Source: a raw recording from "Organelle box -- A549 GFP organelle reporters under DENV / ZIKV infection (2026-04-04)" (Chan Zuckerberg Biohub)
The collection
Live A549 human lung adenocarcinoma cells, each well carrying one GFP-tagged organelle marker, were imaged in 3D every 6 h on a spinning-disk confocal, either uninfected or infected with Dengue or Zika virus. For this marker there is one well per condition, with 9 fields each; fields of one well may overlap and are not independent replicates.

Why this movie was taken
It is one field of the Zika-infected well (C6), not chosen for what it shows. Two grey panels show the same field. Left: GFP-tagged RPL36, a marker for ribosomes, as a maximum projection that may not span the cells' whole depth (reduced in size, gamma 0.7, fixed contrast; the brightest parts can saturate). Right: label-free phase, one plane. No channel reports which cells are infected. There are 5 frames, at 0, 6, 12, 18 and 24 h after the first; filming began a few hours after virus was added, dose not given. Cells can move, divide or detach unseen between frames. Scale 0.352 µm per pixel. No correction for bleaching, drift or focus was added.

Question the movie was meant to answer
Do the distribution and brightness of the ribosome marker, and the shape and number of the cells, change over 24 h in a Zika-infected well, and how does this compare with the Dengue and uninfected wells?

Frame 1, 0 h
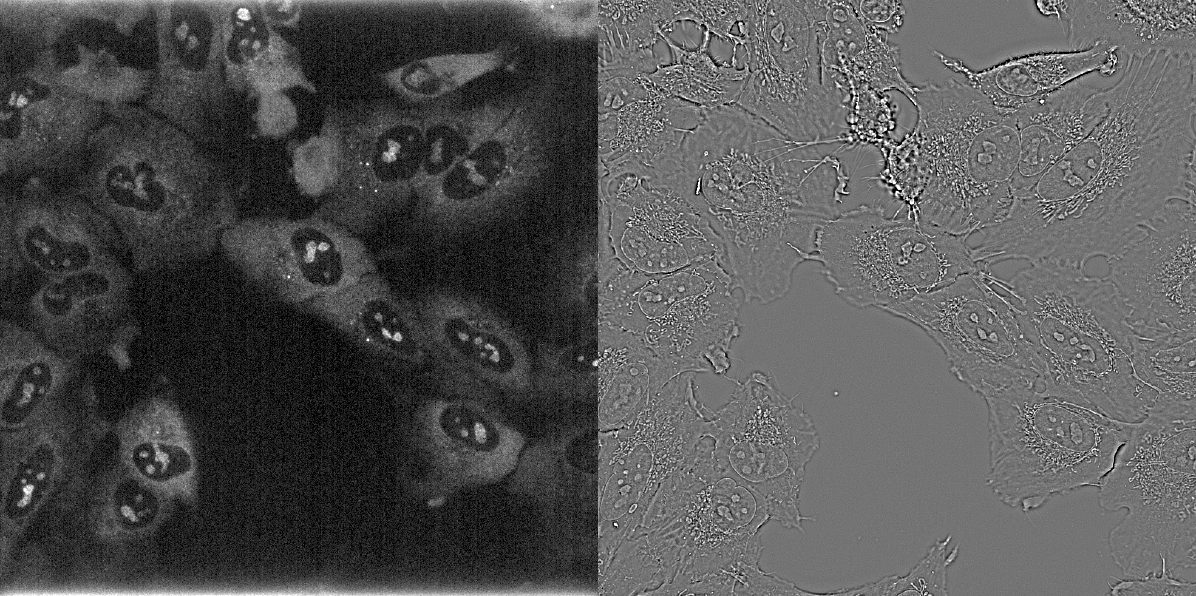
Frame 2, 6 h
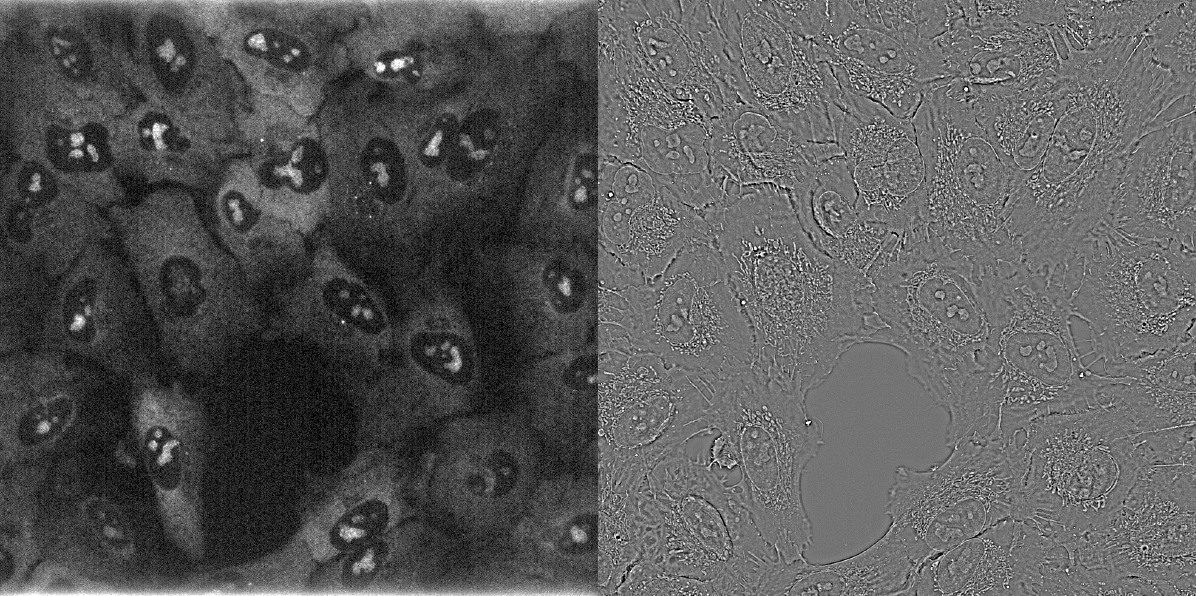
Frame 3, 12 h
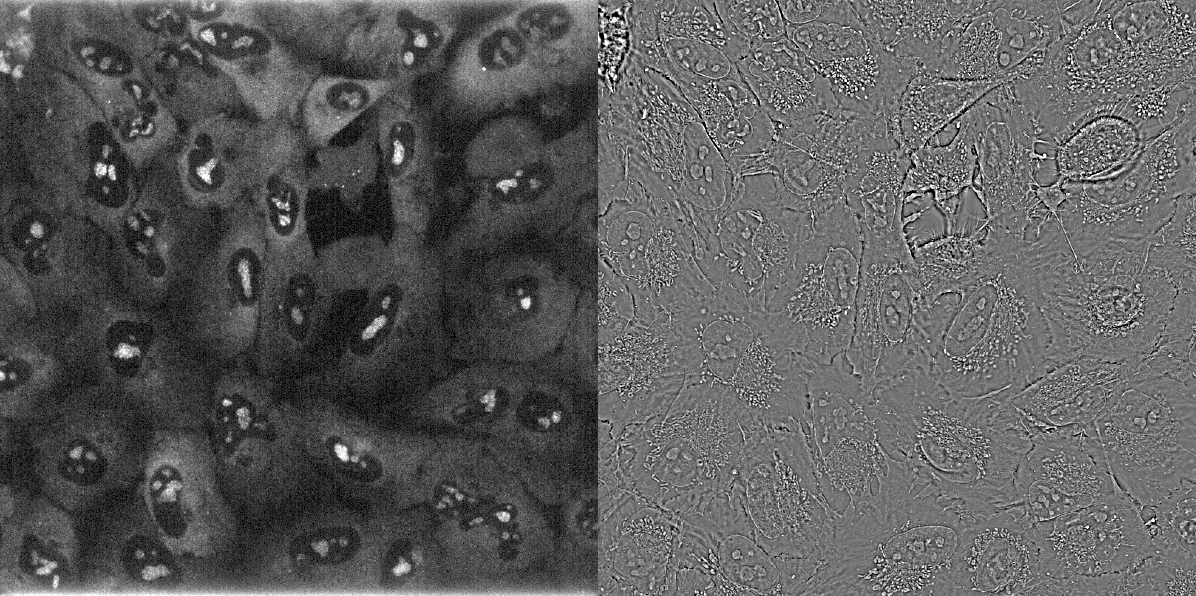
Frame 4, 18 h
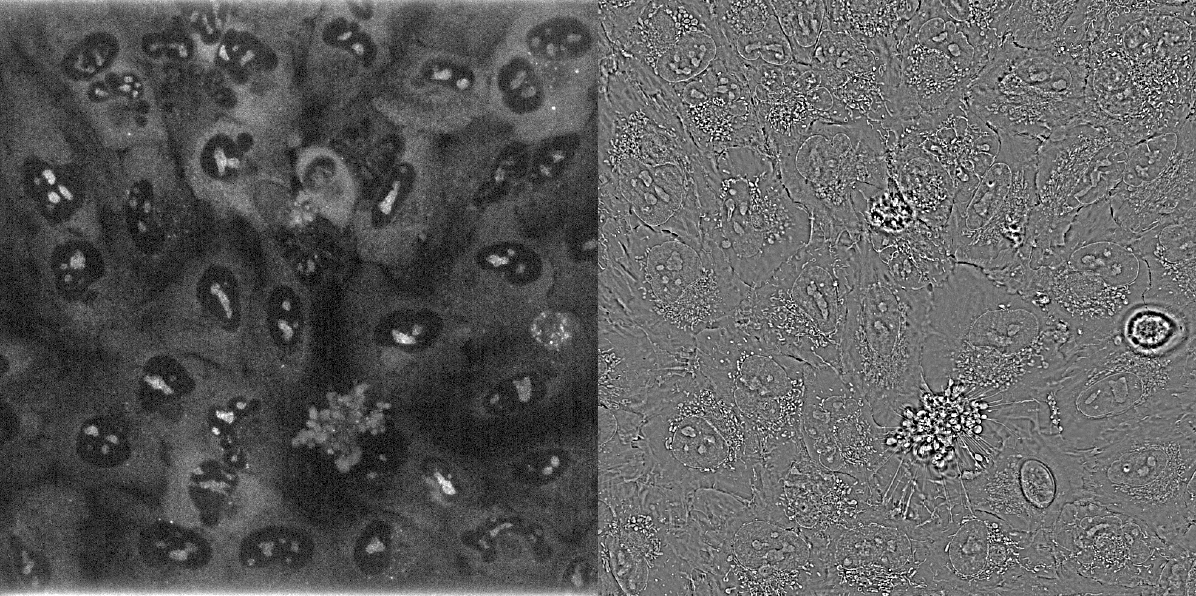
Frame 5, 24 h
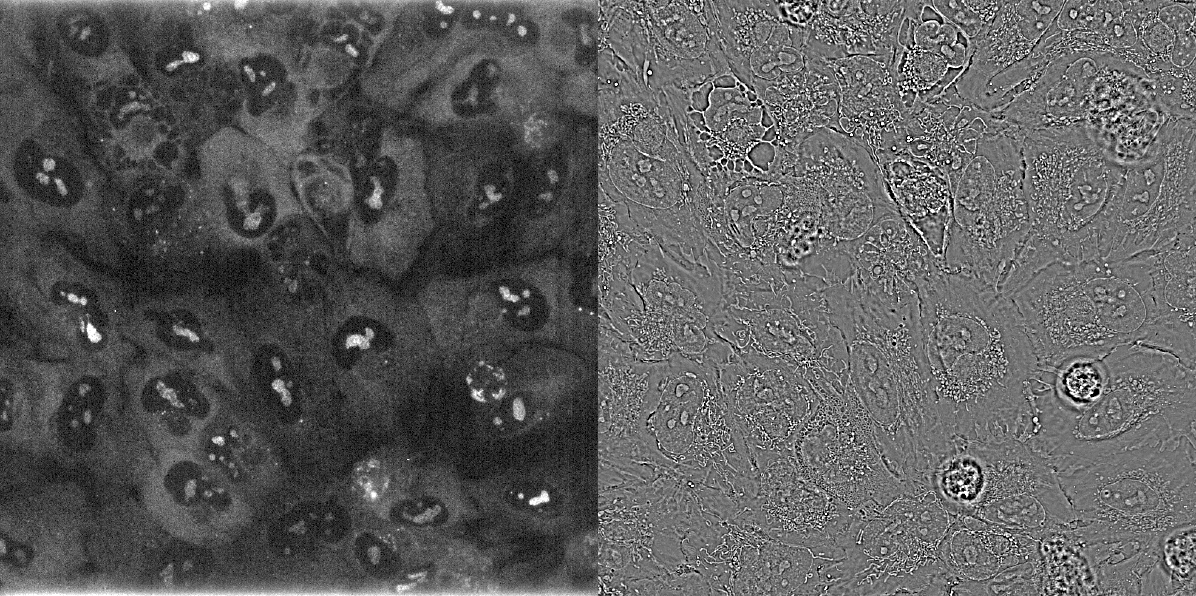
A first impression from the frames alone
Nuclear deformation may precede vacuolation in the same cell. At 24 h this cell carries large clear vacuoles that exclude RPL36, and its nucleus is reduced to an arc around a rounded RPL36-containing mass. A cell in nearly the same place already has a lobed nucleus with several small nucleolar spots at 12 h and a beaded, notched one at 18 h, when only small dark holes are present. If it is one cell, the nucleus was deformed at least 6 h before the vacuoles swelled. That order would fit a perinuclear mass, such as the ER-derived replication compartment known from other Zika work, forming first and ER swelling following. It is also possible that a cell with an already abnormal nucleus was simply more fragile. The identity of the mass and the continuity of the cell are inferences.

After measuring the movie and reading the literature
Bent nucleus seen before a cell fills with vacuoles
In a well given Zika virus, one lung cell ringed by large clear compartments at 24 h probably already had a bent, lobed nucleus beside a grainy mass 6 to 12 h earlier, but only 2 of the 6 such ringed cells we found in four infected fields showed this order, so a bent nucleus does not clearly lead to vacuoles.

Two needed tests could not be made. Dense tracking is impossible at 6 h spacing, and nuclear shape could not be counted: segmentation missed the focal nucleus and shuffled panels were recognisable. The one count available, of ringed cells, does not favour the claim.

The cell itself is real. At 24 h a thin arc of nucleus lies over a rounded granular mass, within a ring of clear compartments. At 18 h the likely predecessor has a beaded, notched nucleus beside a granular patch, with two small dark balls and no large vacuoles. At 12 h a two-lobed, C-like nucleus lies beside a similar patch. Neighbouring nuclei match by eye, but frame-to-frame correlation is below 0.2, so identity is inferred, about 80% per step. If it holds, deformation was present 6-12 h before the large compartments were seen.

The compartments are darker than the mass, 44-45 against 72, and less dark than true gaps, 24-28. However, they equal the neighbour's dim cytoplasm, 46, so retraction spaces over a thin neighbour remain possible. The mass contains RPL36 signal but is dimmer than the cytoplasm beside it at 12 and 18 h, so it is not a ribosome-rich body by this measure. Maximum projection could exaggerate the notch or fill vacuoles; arc, mass and ring are nevertheless visible in the single phase plane.

In three Zika fields and one Dengue field I accepted six ringed cells. Two, the focal cell and one in ZIKV_8, had a deformed nucleus beforehand. Three had oval or near-round nuclei when ringed: two Dengue cells and a ZIKV_8 cell whose bodies may be blebs. One had no assigned predecessor. Neither uninfected field had a ringed cell, but both contain lobed nuclei, as do many Zika-well cells without vacuoles. A bent nucleus is therefore neither shown to be needed nor shown to be sufficient, and coincidence is a strong rival.

Both halves are known. The nearest paper opened reports Zika replication vesicles clustered beside the nucleus in A549 cells. ER-derived vacuoles with paraptosis-like death are reviewed in PMC6971992, and nuclear alterations with vacuoles are reported in infected myoblasts. Only their order in a live cell is left as new, and the key time-lapse paper could not be opened. The record has no paper.

I conclude that the sequence is probable in one cell and plausible in a second. Infection of the cell, ER origin, bending by the mass and any causal link are untested. Imaging every 10-20 min with ER, nuclear-envelope and infection markers would settle it.

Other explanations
Rivals overlap, so the likelihoods do not sum to 100%.
1. Coincidence of two common features, about 40%. For: lobed or multi-part nuclei occur in uninfected fields at 18-24 h and in many Zika-well cells without vacuoles, including a crescent nucleus at (245,210) in this field; 3 of 6 ringed cells have smooth nuclei. Against: lobing looked more frequent in the Zika fields, but that is not a usable count.
2. A different cell moved in, about 20% per 6 h step. For: correlation of 0.13-0.19. Against: neighbours are accounted for and the nucleus-mass layout persists.
3. The ring is retraction space with tethers over a thin neighbour, about 20-25%. For: peripheral, polygonal spaces; their grey equals the left neighbour's cytoplasm; real gaps occur at 12 h in this field. Against: many closed rounded profiles between cytoplasmic walls; darker gaps read 24-28.
4. Abnormal division or micronucleation made a lobed, fragile nucleus, about 15%. For: separate dark balls and several nucleolar spots at 12-18 h. Against: not testable without a DNA marker; the mass lies in the concavity.
5. Projection or focus made the shapes. As the whole explanation, under 5%: arc, mass and ring also appear in the single phase plane. In part it could have: a maximum projection can overlay cytoplasm on the nucleus so that a whole nucleus looks notched, or fill a vacuole with signal from above.

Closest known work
Nearest opened: PMC13288479 (passages). In A549, ZIKV and WNV replication vesicles cluster on one side of the nucleus at the microtubule-organizing centre, in vimentin and microtubule cages; about 80% of ZIKV-infected cells at 24 hpi. Same: cell line, virus, juxtanuclear mass. Differs: fixed stains; no nuclear-shape-then-vacuole order in the passages read.
PMC6971992 (opened): review citing Monel 2017, time-lapse and electron microscopy of ER-derived vacuoles and paraptosis-like death in ZIKV-infected cells. Same: vacuolation. Monel itself (PMC5470047) could not be opened, so an earlier nuclear description there cannot be ruled out.
PMC7508361 (opened): ZIKV-infected myoblasts at 48 h show nuclear alterations and strong vacuolization by electron microscopy. Same pair of features; differs: fixed, other cell type, no order.
PMC8699624 (abstract; word search in a check, no match for indentation, deformation, nuclei or vacuoles): toroidal ZIKV viroplasm with microtubules in its core and around it.
PMC13517270 (opened, passages): ER-derived compartment beside the nucleus; no vacuolation order in the passages read.
PMC10766649 (opened): SUN2 in flavivirus replication; no nuclear deformation order in the passages read.
PMC9555206 (search only): ZIKV-induced vacuoles in neural progenitors. PMC2593798 (search only): juxtanuclear huntingtin aggregates indent the nuclear envelope.
Left as new: only the order of the two features in one, perhaps two, live cells.

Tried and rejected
- Automatic nuclear segmentation with solidity: missed the focal nucleus and outlined dark gaps. Its output, which showed no consistent Zika-uninfected difference, is unusable either way.
- Registration: first attempt failed on a library argument; restricted correlation gave 0.13-0.19, too weak to prove identity.
- Flipped, shuffled panels for blind counting of lobed nuclei: fields were recognisable, so no count is claimed.
- Other phase-outlined cells in the main movie: the 12 h one contains real gaps; the two at 24 h were too ambiguous and were left out of the 6.
- A ZIKV_8 cell near (423,400), with curved nuclear pieces around a granular mass at 24 h: the spaces beside it may be gaps; not counted.
- Uninfected phase-outlined spaces (second picture): gap at a cell edge, not a ring of vacuoles.

